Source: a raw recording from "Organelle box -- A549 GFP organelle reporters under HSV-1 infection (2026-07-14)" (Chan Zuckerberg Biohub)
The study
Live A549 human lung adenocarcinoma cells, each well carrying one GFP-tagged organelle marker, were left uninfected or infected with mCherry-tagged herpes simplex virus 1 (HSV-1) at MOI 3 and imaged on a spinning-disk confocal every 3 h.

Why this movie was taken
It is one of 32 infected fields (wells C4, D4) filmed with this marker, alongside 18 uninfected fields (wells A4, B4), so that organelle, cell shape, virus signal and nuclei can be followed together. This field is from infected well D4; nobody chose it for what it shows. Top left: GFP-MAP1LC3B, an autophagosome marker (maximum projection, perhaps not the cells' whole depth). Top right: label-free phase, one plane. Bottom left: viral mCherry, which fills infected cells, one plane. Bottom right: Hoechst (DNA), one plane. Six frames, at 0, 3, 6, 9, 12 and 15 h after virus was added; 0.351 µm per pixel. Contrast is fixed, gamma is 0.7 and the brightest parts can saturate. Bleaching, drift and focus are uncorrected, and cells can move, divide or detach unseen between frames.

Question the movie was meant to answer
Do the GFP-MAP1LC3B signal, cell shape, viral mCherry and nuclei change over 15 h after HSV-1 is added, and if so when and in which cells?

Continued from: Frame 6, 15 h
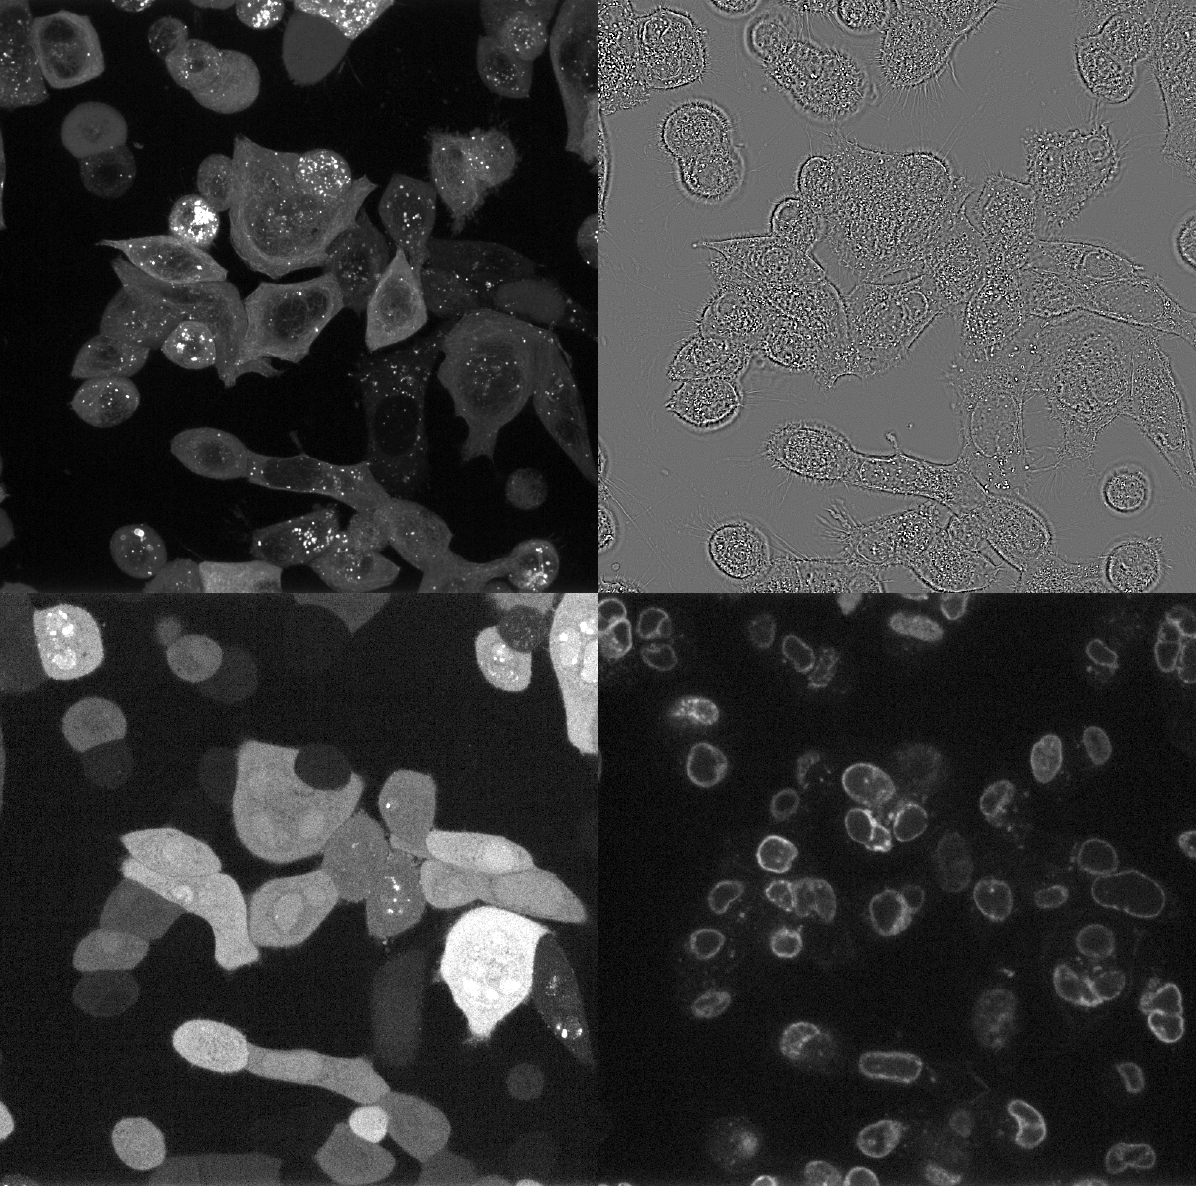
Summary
HSV-1 takes over nuclear transcription, makes viral proteins and replicates its DNA in compartments that crowd out host chromatin. At 0 h, the A549 cells form a spread sheet with mostly diffuse LC3B and some basal puncta. By 3 h, they contract while viral mCherry is not yet securely detectable; uninfected cells spread instead. mCherry appears weakly in about ten cells by 6 h, rises strongly by 9 h, then reaches later cells through 12–15 h. Chromatin moves to the nuclear rim from 6 h and does so in most nuclei by 15 h, consistent with growing replication compartments. Two multinucleate bodies with uniform mCherry probably formed by fusion by 6 h. LC3B puncta become commoner from 3 to 9 h, then thin out in strongly mCherry-positive cells, while bright puncta persist in cells with little or no mCherry. This fits viral restraint of autophagy, through ICP34.5 on Beclin 1 but also Us11 or Us3, which may matter more in non-neuronal cells (PMC9655901). Most infected cells stay attached and keep their mCherry, so widespread lysis has not occurred.

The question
Yes, for most of it. Viral mCherry: not secure at 0 and 3 h, first clear at 6 h, then rising asynchronously; about 26% of nuclei lie in positive cells at 6 h, 56% at 9 h, 82% at 12 h and 88% at 15 h. Nuclei: rim chromatin from 6 h, about 60% by 15 h against under 10% in two uninfected fields. Cell shape: cover falls from 89% to 49% by 15 h, with similar falls in two other infected fields, whereas both uninfected fields keep spreading. Contraction therefore follows virus addition rather than imaging, though its start before the reporter, and in mCherry-negative cells, leaves the inoculum or undetected infection possible. LC3B changes cell by cell: puncta cover rises from about 4% to 6% between 3 and 9 h, while uninfected fields stay below 2%, and then declines. From 12 h it is lowest in the brightest mCherry cells. The lens-shaped positive cell lost its few puncta by 3 h, before its mCherry appeared. Autophagic flux remains unknown.

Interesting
1. Some rounded cells respread during infection: one becomes a spindle between 12 and 15 h as its mCherry rises, and a cell beside the brightest fused body elongates. Rounding may thus be reversible rather than terminal. Fairly sure of the shape change, unsure of the cause. Test: faster imaging with adhesion and actin markers.

2. LC3B puncta and mCherry are inversely related: at 12 h puncta fill 7–12% of cell area with little or no mCherry but 2–4% of the brightest, in three infected fields. Both exceed or match uninfected cells (1–2%), so infected wells may first gain puncta, then lose them as viral proteins accumulate; alternatively, autophagy may delay the virus, or stressed cells express poorly. A puncta-packed round cell that dims at 15 h as its weak mCherry doubles fits the first reading. Fairly sure of the pattern, unsure of cause. Test: ATG5 knockout, bafilomycin, ICP4 and death staining.

3. mCherry concentrates over many nuclei at 12–15 h, with bright patches in the fused body from 9 h, but is nearly even in some cells. Viral protein may gather in replication compartments, though thickness could contribute. Moderately sure. Test: ICP8 staining, z-stacks and a viral polymerase inhibitor.

